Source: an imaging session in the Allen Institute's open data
# Running makes changed and missing pictures stand out in mouse visual cortex, most strongly in one tier

A mouse watched a stream of pictures it knew well, with nothing to earn. Again and again it broke into a fast run, then sat still for a minute or more. Its visual cortex treated the same stream very differently in the two states. During running, excitatory cells about 275 µm below the surface answered a change of picture with nearly three times their usual response, and a few of them fired in large bursts when a picture failed to appear. At rest, both signals shrank sharply. Only 100 µm higher, a second population marked the changes weakly during running and not at all at rest, and fast running made it quieter overall. The split appeared in both of the areas recorded.

The measurements come from one session in one mouse. Results from other work are attributed, and the mechanisms are proposals.

## The circuit and the experiment

Primary visual cortex (V1) receives the eye's signals through the thalamus and passes them to neighbouring areas, including the lateromedial area (LM). Excitatory cells carry this traffic, under the control of local inhibitory cells. Somatostatin cells inhibit their dendrites. VIP cells, named for a peptide they make, inhibit the somatostatin cells and can thereby release the excitatory cells. Running raises activity in several inhibitory classes, so its net effect depends on what the animal sees (Pakan et al., 2016, eLife; Dipoppa et al., 2018, Neuron).

The mouse, a 140-day-old female, had been trained to lick when a repeating picture changed. She had seen these eight natural pictures in 35 earlier sessions. On this day the spout was withdrawn. For an hour, a picture appeared for 0.25 s every 0.75 s. It changed 354 times, and 222 flashes were omitted, leaving the screen grey. Five minutes of grey came before and after, and ten showings of a 30 s film ended the session.

The calcium indicator GCaMP6f reported on 760 excitatory cells about 11 times a second, at depths of 175, 275 and 377 µm in V1 and 73, 175 and 275 µm in LM. Most lay at 175 µm (440 cells) or 275 µm (239 cells). Below, "activity" means firing inferred from calcium transients. The neuropil, the mesh of fibres around the cells, brightened 50 to 75 ms after a picture appeared, as expected for a visual response.

The basic picture code was ordinary and sparse. Half the cells (51%) distinguished between pictures, most of these favouring just one, and the median cell produced only 1.2 detectable events a minute. What made the session informative was the mouse's even division of her time. She ran during 44% of flashes, at a median 47 cm/s, and was still during 49%. Her pupil was 35% wider when she ran.

## A few cells fire into the gap, mostly during running

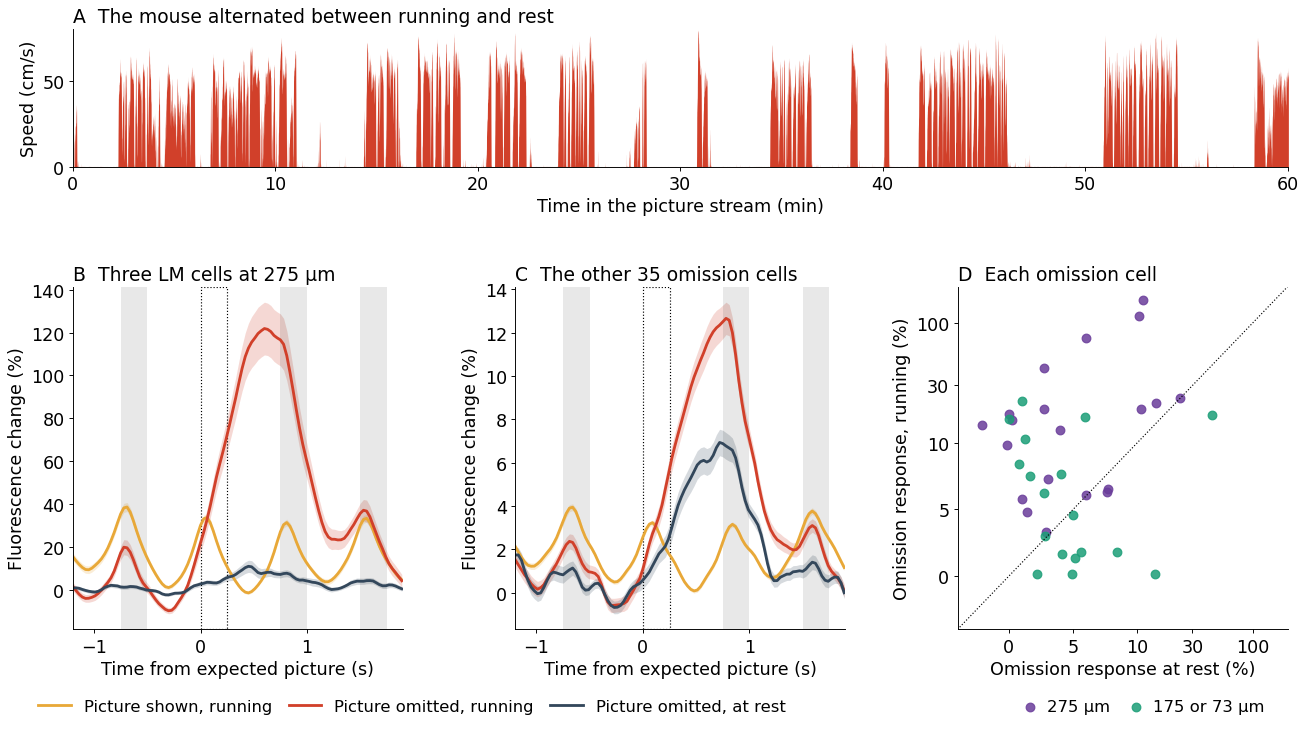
*Grey bars mark pictures and the dotted box marks the omitted one. Shading is the standard error. In D, cells above the diagonal responded more during running, and both axes are compressed above 10%.*

Thirty-eight cells (5%) became more active when a picture was omitted, about half of them at 275 µm and the rest in shallower planes. No cell passed the same test on ordinary flashes, and cells picked from half of the omissions responded again in the other half. The signal came from the cells themselves: their raw fluorescence rose by 6%, against 0.4% in the surrounding neuropil.

The response was very unequally shared. Three separate cells in LM at 275 µm supplied 81% of the extra activity among the 80 cells imaged there. When the mouse was running, an omission raised their fluorescence by 114% on average. When she was still, the same event raised it by 9%. The other 35 cells leaned the same way more mildly, at 10% against 6%. That lean came from the cells at 275 µm (13% against 5%), while the shallower ones averaged about the same in both states (7% against 6%). Sixteen of the 38 responded significantly more during running. At least two, in the shallowest LM plane, did the opposite and preferred rest.

Running acted more like a switch than a dial, since the pooled response did not grow with speed. It also did not depend on which picture was missing, and the difference between states survived matching the horizontal direction of gaze. A moderately wide pupil was not enough. The 38 cells averaged 19% during running and 6% at rest, whether the resting pupil was wide or narrow. Only 20 resting omissions had a wide pupil, however, so the highest levels of arousal cannot be separated from locomotion.

A survey of this dataset found that excitatory cells generally ignore omissions, except at middle depths of LM (Najafi et al., 2025, iScience). This session suggests that such an exception can rest on a handful of cells, and on whether the animal happens to be moving.

## Most omission cells are cells that pictures suppress

The three strong LM cells did not wait to discover that a picture was missing. During running, their average activity began to rise about 0.15 s before a picture was due, although each cell fired detectably before only 11 to 22% of pictures. If the picture came, it silenced them within about 0.12 s, cutting their activity to less than a tenth. If it did not, the same rise continued for roughly another half second. Their omission response thus looks like an ordinary ramp that nothing interrupts. Pictures suppressed the other 35 cells less completely, lowering their summed activity by roughly a third.

The response was also more than a return to baseline. During running, the three LM cells were about 18 times as active in an omission as on the long grey screens, and about 10 times by the least favourable comparison. The preceding pictures seem to prime a rebound. The other 35 cells overshot by only about twofold.

Suppression extended beyond this group and worked on two time scales. Ninety-five cells, including 23 of the omission cells, were less active during pictures than in the grey moment before. With running and rest weighted equally, fifty cells were held down over the hour to less than half their activity in both long grey periods, where chance would give about nine. Only six of these fifty were omission cells, so being suppressed does not by itself produce a rebound. Although a quarter of all cells more than doubled their activity during the picture stream, the population as a whole was only 1.2 times as active as on grey.

VIP cells are known to be suppressed by familiar pictures and to ramp up through omissions, a pattern that is rare among excitatory cells (Garrett et al., 2020, eLife). A plausible guess is that the omission cells are unusually sensitive to the release that VIP cells provide. That would explain both their timing and the preference of many for running. No prediction is required. Electrical recordings show cortical ramps passing smoothly through the time of a missing picture (Nitzan and Buzsáki, 2025, Science Advances), and similar ramps occur in untrained mice (Huang et al., 2026, Science Advances). With only one flash interval, this session cannot tell a learned clock from recovery after inhibition.

## Running amplifies the first flash far more than its repeats

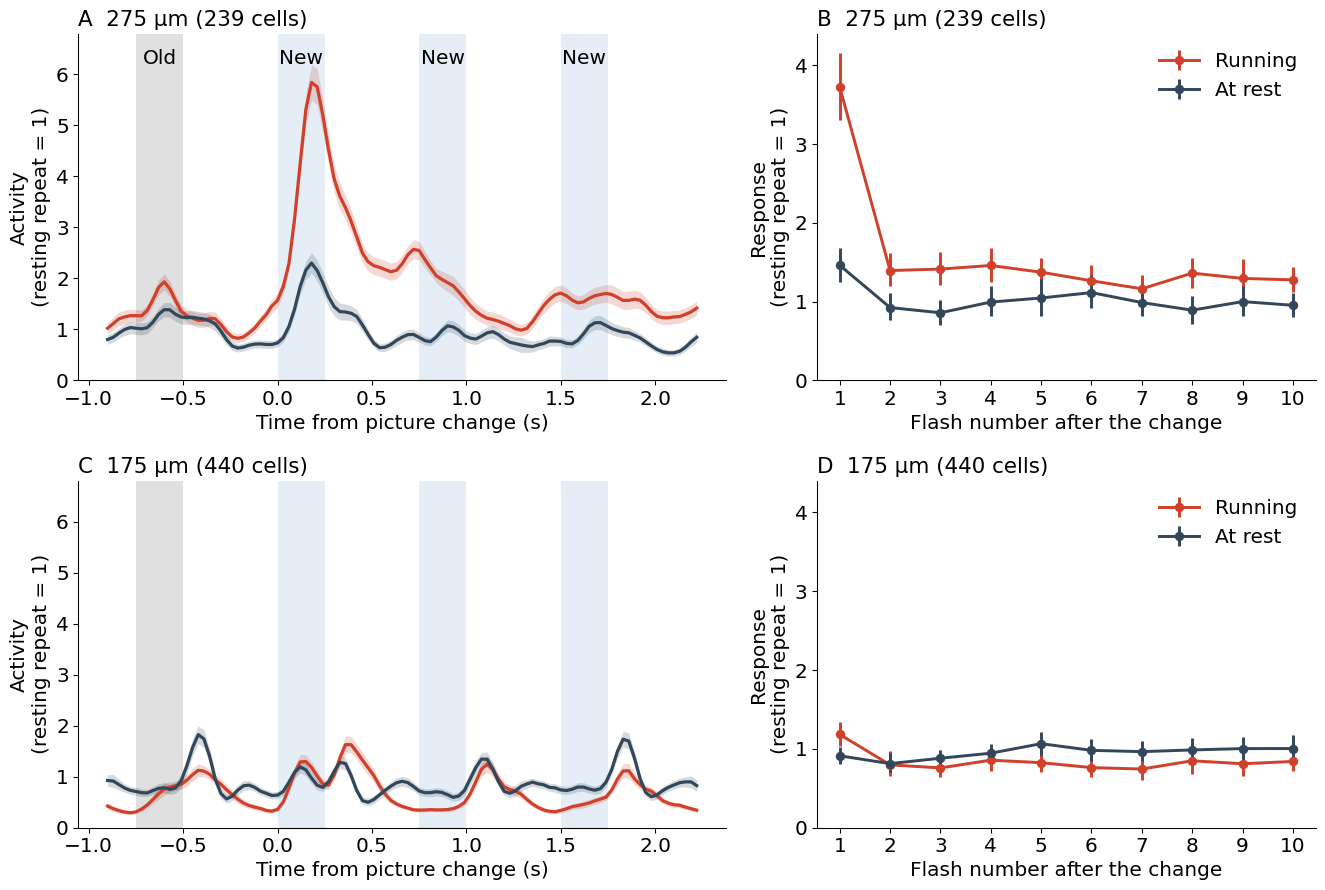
*V1 and LM are pooled. "New" means a different picture from the same familiar set. Bars in B and D are 95% intervals.*

At 275 µm, running multiplied the response to a changed picture by about 2.5 (95% interval 2.1 to 3.1). It multiplied the response to the fifth through tenth flashes by only 1.3 (1.1 to 1.5). A change therefore evoked 2.9 times the response to a repeat during running, and 1.5 times at rest. Much of this was recruitment. In the running mouse, 7.1% of these cells fired on a change and 2.4% on a repeat. At rest the figures were 3.0% and 1.9%.

A downstream cell that simply summed this population would rank a change above a repeat 86% of the time during running. At rest it would manage 61%, where guessing gives 50%. The mouse herself showed no reliable slowing after changes or omissions.

The advantage lasted for a single flash. By the second, 0.75 s later, the response was within about 10% of its final level. Recovery was slower. After an omission had given the circuit 1.25 s of grey, the returning picture evoked only 1.4 times the usual repeat response in the running mouse.

The extra boost for changes held for all eight pictures, in both halves of the hour and with gaze matched, and it was stronger in V1 than in LM. It was smaller in the fluorescence itself, where running multiplied changes by 2.2 and repeats by 1.5, so inferring firing from calcium probably exaggerates it. Arousal may also contribute. With a wide pupil at rest, change responses were 1.6 times as large as with a narrow one, and repeat responses 1.3 times.

Synapses that weaken with use can hold a memory of the last picture and support this task (Hu et al., 2021, PLoS Computational Biology). A changed picture would arrive through rested synapses. Uniform amplification would leave the ratio of change to repeat untouched, so something more is needed. One possibility is that running brings many cells close to threshold, and only the strong, rested input carries them over.

## Cells at 175 µm answer later and adapt far less

Across both states, changes evoked 2.2 times the repeat response at 275 µm, but only 1.1 times at 175 µm. Running favoured changes in the upper tier too, lifting the ratio from about 1.0 at rest to 1.4, although this showed in distinct calcium transients and not in average fluorescence. Among cells that distinguished pictures, 48% adapted significantly at 275 µm and 9% at 175 µm. The gap remained between cells of similar overall activity. The only seven cells whose responses grew significantly with repetition all lay at 175 µm, but most overlapped a cell in the deeper image, whose signal may have distorted theirs.

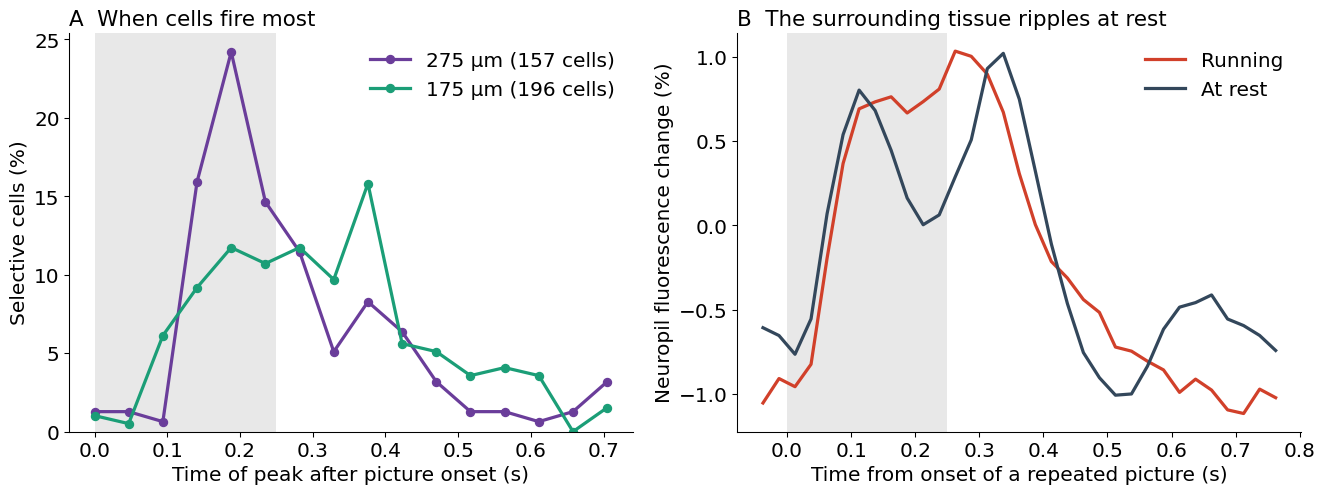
*Grey marks the picture. A shows when each selective cell peaked for its favourite picture. B shows the neuropil averaged over all six planes.*

The 175 µm cells also fired later, typically by about 0.06 s. Half of the selective ones (49%) peaked more than 0.3 s after picture onset, when the screen was grey again, against 31% at 275 µm. They still carried the picture well. During running, this population's activity alone identified a repeated picture on 80% of held-out flashes, where chance is 12.5%. The 275 µm cells, though little more than half as many, did about as well (77%). The tiers thus differed in how strongly they marked a change, while both kept reporting what was there.

This was no smooth gradient with depth. The small samples above and below, at 73 µm in LM and 377 µm in V1, both preferred changes, by 1.9 and 1.8 times. The 23 deepest cells also shared the effect of running, which raised their ratio from about 1.4 to 2.3. The 175 µm cell bodies looked about a quarter smaller in cross-section than those at 275 µm, but the deeper images were blurrier, and neither size nor depth establishes a layer or cell class. As a guess, the strong first response of neighbouring tiers recruits inhibition that cancels most of the first-flash advantage in these cells. As that inhibition adapts, their responses would hold steady or grow.

## Fast running pushes the two tiers in opposite directions

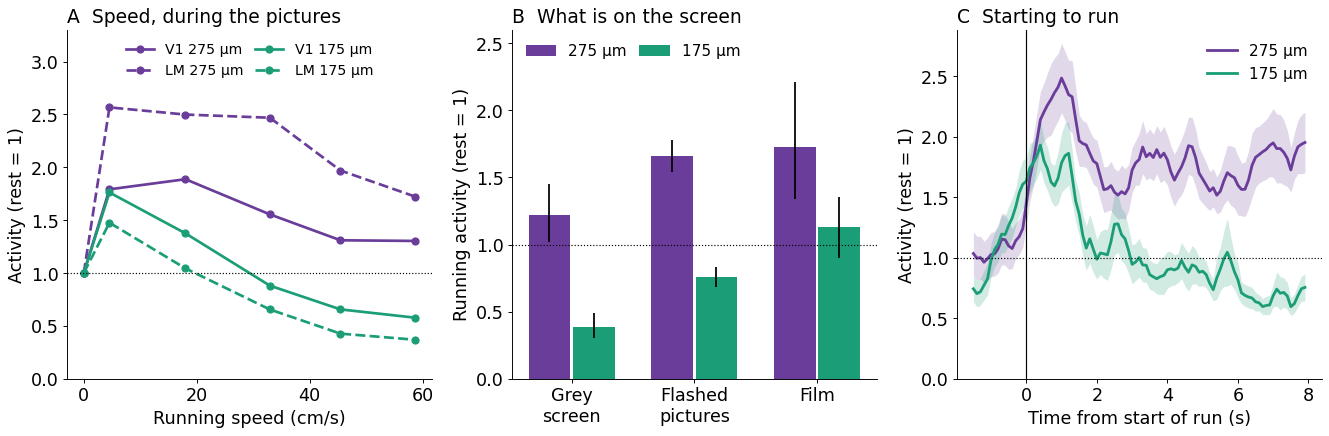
*The dotted line is activity at rest. Bars in B are 95% intervals, and shading in C is the standard error.*

During the picture stream, running significantly excited 31% of cells at 275 µm and suppressed 11%. At 175 µm the proportions were reversed, with 8% excited and 34% suppressed. Slow movement, mostly at starts and stops, raised activity there about 1.6-fold, but above 40 cm/s it fell to 56% of its resting level. A wide pupil at rest caused no such fall.

The suppression depended on the screen. Running reduced activity at 175 µm to 39% of rest on plain grey and to 76% during flashed pictures. During the film it had no reliable effect (113%). The film came last, in a single block, but the grey period just before it still showed strong suppression.

That dependence argues against cells simply slipping out of focus as the mouse ran, which should happen whatever the screen showed. The suppression also held for large calcium transients alone. The two depths were imaged simultaneously and can contaminate each other, yet their differences in suppression and adaptation persisted in cells with no overlapping partner in the other plane.

Other work finds that running has weak, mixed effects on excitatory cells viewing grey, while generally boosting their visual responses (Dipoppa et al., 2018). The present pattern would follow if fast running added steady inhibition at 175 µm, which rich visual input can overcome.

The start of a run was a separate event. Over 50 clean starts, both tiers doubled their activity in the first second, and the 175 µm cells sank below their resting level only several seconds later. Their activity had already risen 1.6-fold between 0.5 and 0.15 s before the wheel turned, when the deeper cells showed no reliable rise. This need not be a motor plan. The early rise was larger when the eyes moved too, the brain was already shifting under the microscope, and no single cell showed it reliably. It may reflect the eye and body adjustments that precede a run.

## At rest, the response breaks into separate peaks

Rest changed the shape of the response as well as its size. During running, a repeated picture produced one sustained wave in the neuropil (panel B of the timing figure). At rest the average response had three peaks, at about 0.11, 0.34 and 0.66 s. The component near 4 Hz was three times as large at rest, and it grew in all six planes. The first two peaks could be responses to the picture's appearance and disappearance, whose spacing would itself produce that frequency. The smaller third peak arose on an unchanging grey screen, and no fourth followed when the next picture was omitted.

Electrical recordings show bouts of 3 to 6 Hz rhythm in visual cortex when mice pause (Nitzan and Buzsáki, 2025). Each picture may set off a brief ripple of this kind, through alternating inhibition and rebound, although imaging at this rate cannot distinguish a rhythm from a single rebound. The resting cortex still saw the pictures. The whole population's activity identified a repeated picture on 85% of flashes at rest, against 96% during running.

## An hour of repetition leaves picture responses intact

Adaptation that acted within a second did not accumulate over the hour. With running and rest weighted equally, picture responses in the last 20 minutes were 1.05 times those in the first 20. The change response at 275 µm during running was also undiminished. Cells kept their preferences: early and late tuning correlated at a median 0.80, close to the 0.84 between interleaved trials. After 35 sessions with these pictures, any slow habituation had probably run its course.

The omission cells were a possible exception to this stability. Their response during running grew from 13% to 24% between the first and last 20 minutes, and their ramp before ordinary pictures grew 1.6-fold. Their resting response did not grow. The trend rests on just 14 episodes of running and is borderline when each episode counts once. The pupil was also 6% wider in the late runs, so it could reflect a slow rise in arousal as easily as learning.

## What this suggests about the circuit

In this mouse, the identity of a familiar picture was available throughout the hour, in both tiers and both states. The prominence of a break in the sequence was far more variable. It depended on depth and on whether the animal was moving, even with no reward at stake. Changed pictures may stand out because their inputs are rested, and missing pictures because a ramp escapes its usual interruption. Running favoured changes over repeats at several depths, but it enlarged both signals most at 275 µm, while lowering overall activity in the tier above. Recording VIP cells alongside the omission cells, with varied flash intervals, would test whether one release from inhibition accounts for both signals.

